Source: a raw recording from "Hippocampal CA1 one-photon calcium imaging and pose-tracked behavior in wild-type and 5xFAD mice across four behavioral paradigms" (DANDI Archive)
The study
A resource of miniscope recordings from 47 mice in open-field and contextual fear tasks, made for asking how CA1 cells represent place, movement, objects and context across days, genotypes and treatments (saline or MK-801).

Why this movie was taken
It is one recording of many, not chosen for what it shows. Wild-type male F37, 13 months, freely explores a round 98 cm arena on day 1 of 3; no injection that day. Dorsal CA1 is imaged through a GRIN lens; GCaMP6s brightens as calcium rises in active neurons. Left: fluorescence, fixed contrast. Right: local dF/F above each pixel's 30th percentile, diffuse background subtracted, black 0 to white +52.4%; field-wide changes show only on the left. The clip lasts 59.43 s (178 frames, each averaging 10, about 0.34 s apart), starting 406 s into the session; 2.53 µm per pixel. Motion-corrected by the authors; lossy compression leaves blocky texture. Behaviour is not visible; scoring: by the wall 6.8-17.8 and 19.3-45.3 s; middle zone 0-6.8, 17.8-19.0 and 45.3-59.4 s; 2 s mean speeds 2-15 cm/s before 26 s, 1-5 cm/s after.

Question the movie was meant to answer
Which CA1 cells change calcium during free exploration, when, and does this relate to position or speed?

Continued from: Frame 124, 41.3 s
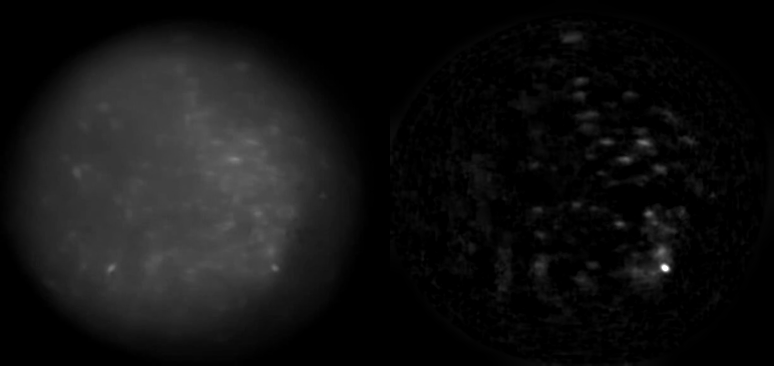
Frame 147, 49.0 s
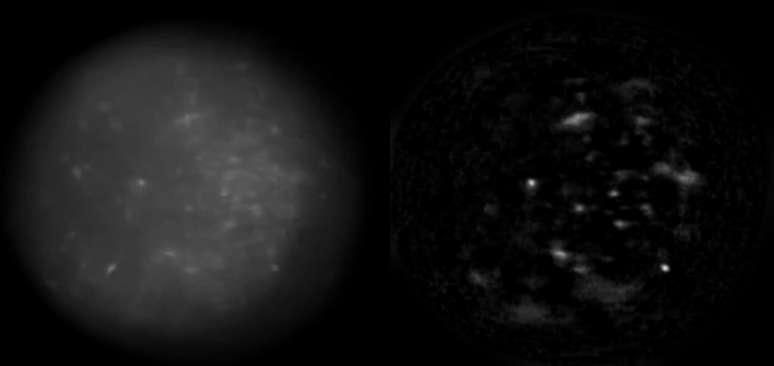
CA1 returns to sparse, shifting firing as the wave's last haze clears. By 46.3 s little glow remains around the persistent compact cell. That cell has been dimming since about 37 s and by 49.0 s keeps a little over half its peak raw contrast. Its calcium halves in about 14 s, against 3-4 s for the oval soma's first transient, so it is still firing or extruding calcium slowly.

The scattered dense-cluster somata fade mostly by 44.0 s, while a source nearer the old wave peaks around 44-45 s. An isolated soma outside the cluster is already faintly raised in raw fluorescence at 44.0 s, clearly active at 45.0 s and strongest near 46.3 s. Because it rose before the mouse entered the middle zone at 45.3 s, that crossing did not start it. The same cell was also active at the start, in the middle zone, and more weakly at 15-19 s, partly by the wall, so it is not tied to one zone. Other somata strengthen by 46.3 and 47.7 s, after the crossing, so changed position could contribute to their firing, but one crossing cannot establish this.

A diffuse band on the cluster's outer side, beyond the old wave, strengthens to 49.0 s. It probably includes neuropil or several cells, but no travelling front is evident yet.

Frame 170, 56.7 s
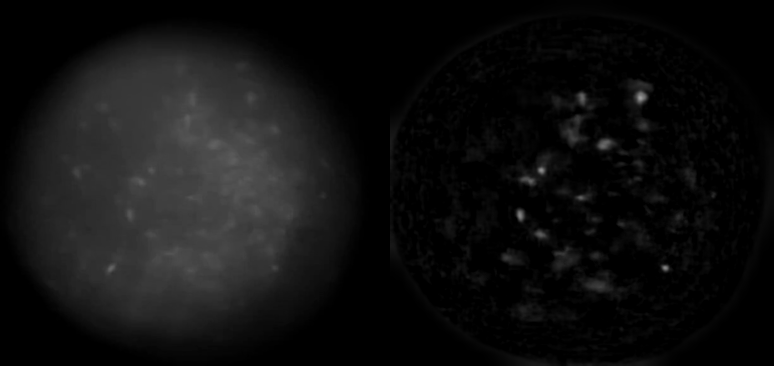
CA1 is back to passing activity among small groups of cells, now while the mouse moves slowly within the middle zone throughout. Outside the dense cluster, the isolated soma weakens by 53.1 s. A close neighbour takes over by 54.1 s. The oval soma that fired at 6.4 s fires again, rising from 52.7 s and strongest around 54-55 s before declining. Its two transients rise in the middle zone, at 8-15 cm/s the first time and 1-2 cm/s now, so this cell does not need fast running. Two events cannot make it a place cell. A source beside it follows by 55.4 s. This order might suggest spread, but the cells stay discrete and the tissue between them does not fill in, so selective firing fits better than a second wave.

Another soma near the field's edge builds from about 53 s and stays strong, while an elongated source nearby breaks up and fades.

The diffuse band beyond the old wave declines without travelling, so its earlier rise did not start a new front. The wave's persistent cell keeps dimming gradually, over 20 s after the main collapse, so its calcium recovers far later than its surroundings.

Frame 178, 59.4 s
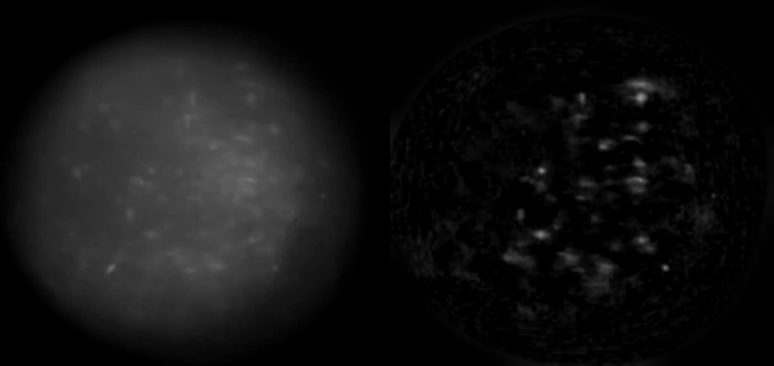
CA1's dense cluster becomes more active as the clip ends. Two adjacent sources, faintly raised before, jump by 57.8 s and strengthen over the next half second or so, and fainter neighbours and a group near the cluster's lower part join by 58.4-59.1 s. Raw fluorescence rises modestly across the whole field at the same time, but the two sources also gain contrast against their surroundings, so they have probably fired. They come up close together in time but stay discrete, which favours shared excitatory drive over a second wave. Some look like thin parallel arcs, so slight residual motion or a focus shift may exaggerate individual rises.

The oval soma fades, while a band beside a persistently bright soma strengthens from 58.4 s, probably neuropil or neighbouring cells.

The mouse stays in the middle zone, so zone cannot explain this recruitment; position within it, a slight speed-up to 4 cm/s or a brief network event remain possible. Across the clip, no zone crossing clearly timed a cell's firing. Slowing was followed by a lasting field-wide dimming, and the largest event was a slow local wave that recovered.

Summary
CA1 pyramidal cells fire sparsely under local inhibition, and GCaMP6s reports the calcium that follows their bursts. From 0 to 18 s, activity passed among single cells and small groups in and around the dense cluster. From about 14-19 s, successive sources on the cluster's outer flank strengthened, and from 19-20 s they merged into a patch many somata wide. This local calcium wave advanced along the flank and inward, its raw fluorescence centre moving roughly 100 µm between 22.5 and 27.5 s, or about 20 µm/s. Compact, soma-sized sources then emerged within its haze. The earliest-lit end began to fade by about 21-22 s, while the wave was still growing, and the leading end followed by 29.5-33 s, despite brief inward regrowth near 30.2 s. Haze cleared before some compact cells, and by 46 s little remained. Between about 26.5 and 34 s, raw fluorescence far from the wave fell roughly 15% and largely stayed low. Discrete cells kept handing over activity elsewhere, and dense-cluster cells brightened together at 57.8-59.4 s.

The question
Partly answered. The movie shows which sources change and when: the close pair at 0 s, an oval soma at 6.4 s and again at 54-55 s, the wave from about 19 to 46 s, cluster somata at 40.3-41.3 s, the isolated soma near 46.3 s and the cluster at 57.8-59.4 s. Relation to position is not established: handovers continued within a single zone, and several rises preceded crossings (5.5 s, 14-18 s, 44-45 s). The oval soma rose both times in the middle zone, once during faster movement and once at 1-2 cm/s, which argues against a need for speed but is only two events. Field-wide brightness fell just after the mouse slowed, yet it had not followed speed before 25 s, so one slowing is not a test. The wave began at 12-13 cm/s, before most of that slowing. Detailed position, heading and repeated visits are missing.

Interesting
1. A slow, confined calcium wave (19-33 s) occurred in a wild-type mouse. Its speed matches the 5-25 µm/s microwaves reported after viral GCaMP expression, there under the synapsin promoter (PMC11265795). A travelling patch also appears in this mouse's day 3 clip, and large confined patches in another wild-type mouse (F34), but not in clips of F36 and F41. High sensor expression, local hyperexcitability or a limited spreading depolarization could explain it. I am confident that it spread and can recur, but not of its cause. Test: compare sensor doses and promoters, record local field and DC potential, and count waves across sessions and genotypes.

2. One compact cell stayed bright after the wave's collapse, its calcium halving in about 14 s against 3-4 s for the oval soma, and remains faintly visible at 59.4 s. It may fire persistently, extrude calcium poorly or be injured. Its persistence is clear; the cause is unknown. Test: follow it on days 2 and 3, with two-photon imaging or electrophysiology in similar cells.

3. The whole field dimmed from about 26.5 s, after slowing and near the wave's peak. CA1 transients are less frequent in inactive mice (PMC4221229), but post-wave depression, altered blood flow or a small focus shift fit too; sharp, steady spots dimmed most, which favours focus. The dimming is clear, its cause is not. Test: compare many slowings with and without waves, using a calcium-insensitive reference channel.

